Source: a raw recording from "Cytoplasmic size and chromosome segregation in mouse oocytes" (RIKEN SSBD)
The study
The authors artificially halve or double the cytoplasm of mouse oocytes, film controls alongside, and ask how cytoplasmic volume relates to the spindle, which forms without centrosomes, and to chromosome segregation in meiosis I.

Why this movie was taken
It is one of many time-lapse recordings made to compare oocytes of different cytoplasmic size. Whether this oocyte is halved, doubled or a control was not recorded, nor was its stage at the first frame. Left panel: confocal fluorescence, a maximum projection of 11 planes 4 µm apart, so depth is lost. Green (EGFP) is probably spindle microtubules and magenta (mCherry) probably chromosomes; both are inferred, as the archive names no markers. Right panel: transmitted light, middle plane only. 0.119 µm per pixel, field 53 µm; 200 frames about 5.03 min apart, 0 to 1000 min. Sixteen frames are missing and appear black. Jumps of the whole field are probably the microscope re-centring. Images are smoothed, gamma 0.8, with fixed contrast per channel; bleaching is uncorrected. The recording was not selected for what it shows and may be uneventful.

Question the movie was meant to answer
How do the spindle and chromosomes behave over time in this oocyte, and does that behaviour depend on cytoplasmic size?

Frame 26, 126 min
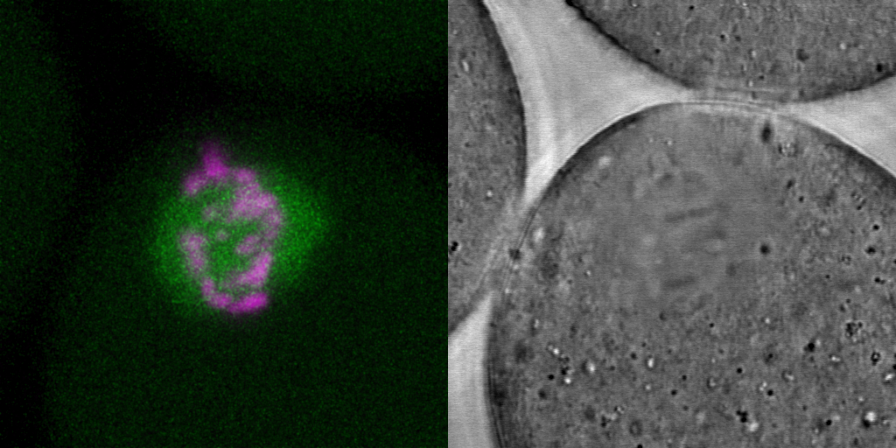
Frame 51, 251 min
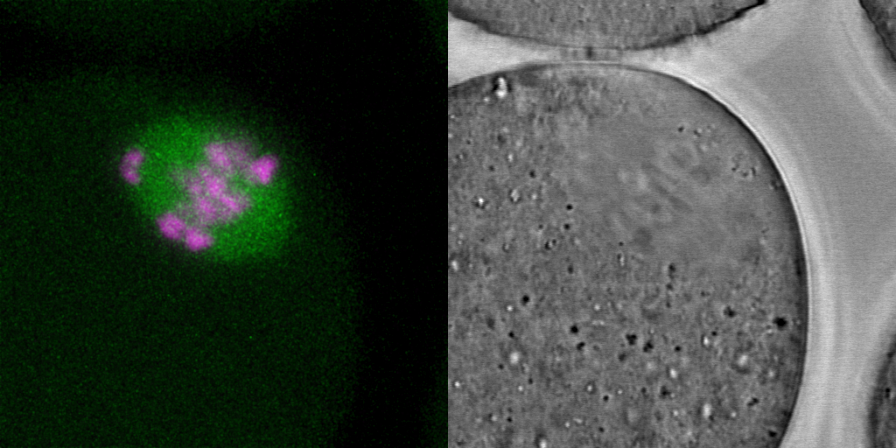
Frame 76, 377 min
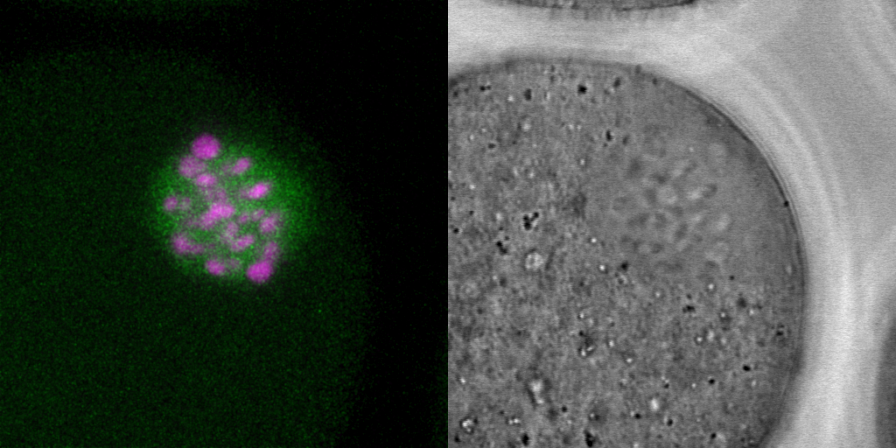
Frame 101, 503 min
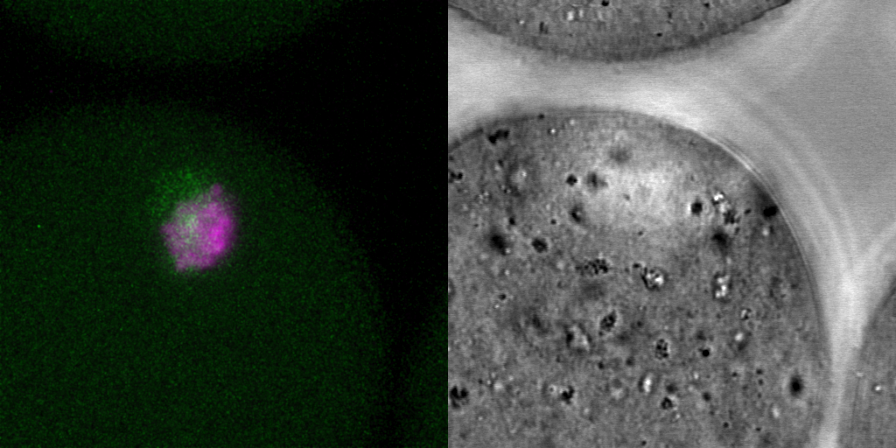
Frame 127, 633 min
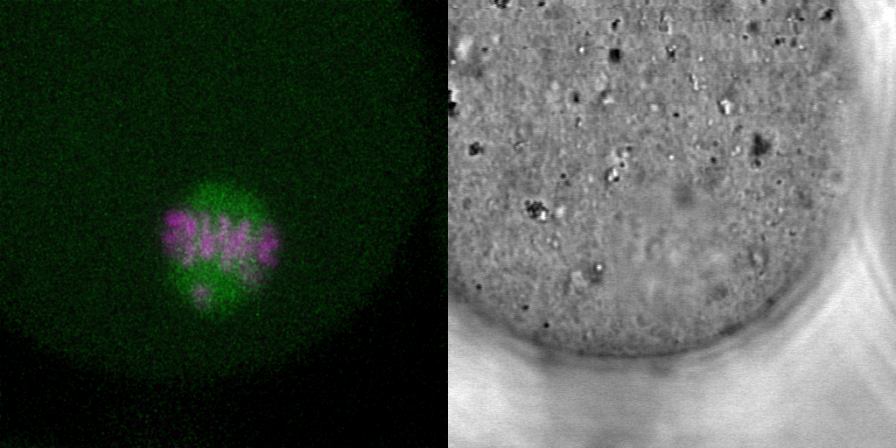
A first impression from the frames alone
Spindle axis appears to swing from near-vertical into the image plane within about 15–20 min at anaphase I onset. Seen: about 20 bivalents lie in a disc at 342–397 min, which fits a plate viewed nearly end-on. My earlier notes record more numerous, side-by-side paired bodies at 417 min and two masses 22 µm apart in the plane at 432 min; by 452 min the long shaft lies in the plane. If the disc was end-on, the axis turned by a large angle around anaphase onset. The side-by-side pairs at 417 min suggest the tilt had begun, because homologues parting along the viewing axis would overlap in projection. The end-on spindle also lay roughly parallel to the nearest visible cortex, and the anaphase spindle lay roughly perpendicular to it. Established: in mouse meiosis I one pole normally leads the spindle to the cortex, and large spindle rotation is better known from anaphase II. Inference: cortical pulling or protrusion may have reoriented the spindle late, or the whole cell may have rolled. The notes never drew this consequence from the two views.

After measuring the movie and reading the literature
Egg spindle swings upright as chromosomes separate
In this mouse egg, and more plainly in one of three sister recordings, the spindle lay along the cell surface as chromosomes began to part and then swung to point through the surface within about 15 minutes, a behaviour already described in print.

A mouse oocyte's first division must place one chromosome set outside the cell, which requires the spindle to point through the cortex. Here it seems not to have done so until chromosomes were already parting.

Two things could not be tested: the movie is a projection, so the 3D axis is inferred, and granules could not be matched between frames at anaphase, so cell roll is excluded only by geometry.

From 281 to 302 min the plate is edge-on and the spindle axis lies 81-90 degrees from the local cortical normal. By 392-412 min about twenty bivalents form a disc and the green outline has shortened from 20 to about 16 um: the spindle is nearly end-on. It sits near the widest section, 10-13 um beneath the edge, so an end-on axis still runs along the cortex. At 417 min there are 34 bodies in an unchanged disc, blurred in the middle plane: anaphase has begun mainly along the viewing axis. After two black frames, at 432 min, masses are 21.5 um apart in the image, 24-31 degrees from the normal, then 13-22.

One measurement goes against a fully parallel start. The disc's short side lies along the cortical normal, as if the plate were tilted up to about 40 degrees that way. The green outline, not lengthened in that direction, says otherwise. The turn is therefore probably large, but its size is uncertain. The side-by-side homologue pairs are not shown; an autocorrelation that detects synthetic pairs finds no common offset.

Projection could mislead here, but not in sibling L44, where everything lies in the image: metaphase 71-86 degrees from the normal, separated masses at 76-89 degrees with two bulges, then 6-10 degrees one frame later; it later reads 16-37 degrees as the protrusion moves in depth. L22 also bulges twice, but its metaphase axis projects 8-18 degrees from the normal, against a general rule. L23 leaves the field. That is one of three siblings.

The cause is unmeasured. Meiosis II rotation is attributed to furrowing and attraction of chromosomes to the cortex or cap protrusion with furrowing. For meiosis I, PMC6168559 already reports untreated oocytes with non-perpendicular cortical spindles that protrude by one pole and divide asymmetrically, and cites an earlier 90-degree rotation. The source abstract does not mention it; its full text was not available.

Verdict: a sound observation of known behaviour. Whether small cytoplasm favours it is untested.

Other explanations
Oblique, not parallel, start (about 15%): the short side of the disc along the normal permits about 40 deg of tilt; the green outline opposes it. The spindle would still turn, by some 20-35 deg instead of about 60-75. | Whole-cell roll as sole cause (about 7%): a rigid roll leaves the spindle-to-cortex angle unchanged, and spindle and polar body stay at the upper-right cortex beside the same neighbours. Rests on geometry, since granules could not be matched. A roll about the normal could explain the earlier 317-342 min change of view. | Projection artefact (about 3%): a maximum projection hides depth and could mimic a turn in this movie, but not the in-plane sequence in L44. | Pre-anaphase reorientation: opposed by the nearly end-on plate at 412 min and the end-on separation at 417 min, except for the possible tilt above. | Another oocyte in the black frames: same neighbours and position, unlikely.

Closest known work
PMC6168559 (opened), the nearest: live mouse oocytes in meiosis I. Most spindles enter anaphase perpendicular, but untreated oocytes with cortical, non-perpendicular spindles (theta >10 deg; n=14 in the distance comparison, against 16 perpendicular) are reported; where one pole anchors after anaphase onset, protrusion follows and division is asymmetric (n=13; by caption, Fig 8f shows it). Its introduction cites an earlier report of a spindle parallel to the cortex in metaphase I that rotates 90 deg after anaphase (original not opened). Same: stage, species, oblique or tangential start, protrusion by one pole. Differs: here mostly seen through depth, in oocytes whose size treatment is unknown. Left as new: nothing established. | PMC8448345 (opened): the same turn in anaphase II, with two protrusions of which one collapses. | PMC3179692 (opened): furrow plus cap protrusion rotate the meiosis II spindle. | PMC7341875 (opened): post-anaphase migration in meiosis I; the rotation/perpendicular search returned only a Methods passage. | PMC6063951 (opened): passages found concern bivalent, not spindle, rotation.

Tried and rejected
Granule patch matching with rotation search: self-match 1.0; real neighbours 0.36-0.45 in three pairs (60-61, 68-69, 69-70), all others 0.19-0.26, at the null of 0.18-0.23; it cannot test a roll at anaphase. Two circle fits locked onto granules or neighbours; replaced by a rim fit, itself weak at frames 87-89, then by fixed-radius fits. Plate ratio as the sole tilt measure: not decisive because the plate may not be circular. Transmitted-light correlation at frame 84 (0.08) is not used alone, as frame 81 gave +0.24 in metaphase. The autocorrelation control uses rigid copies, so it is optimistic. L22 from frame 93 and L23 from frame 90: automated angles unreliable.

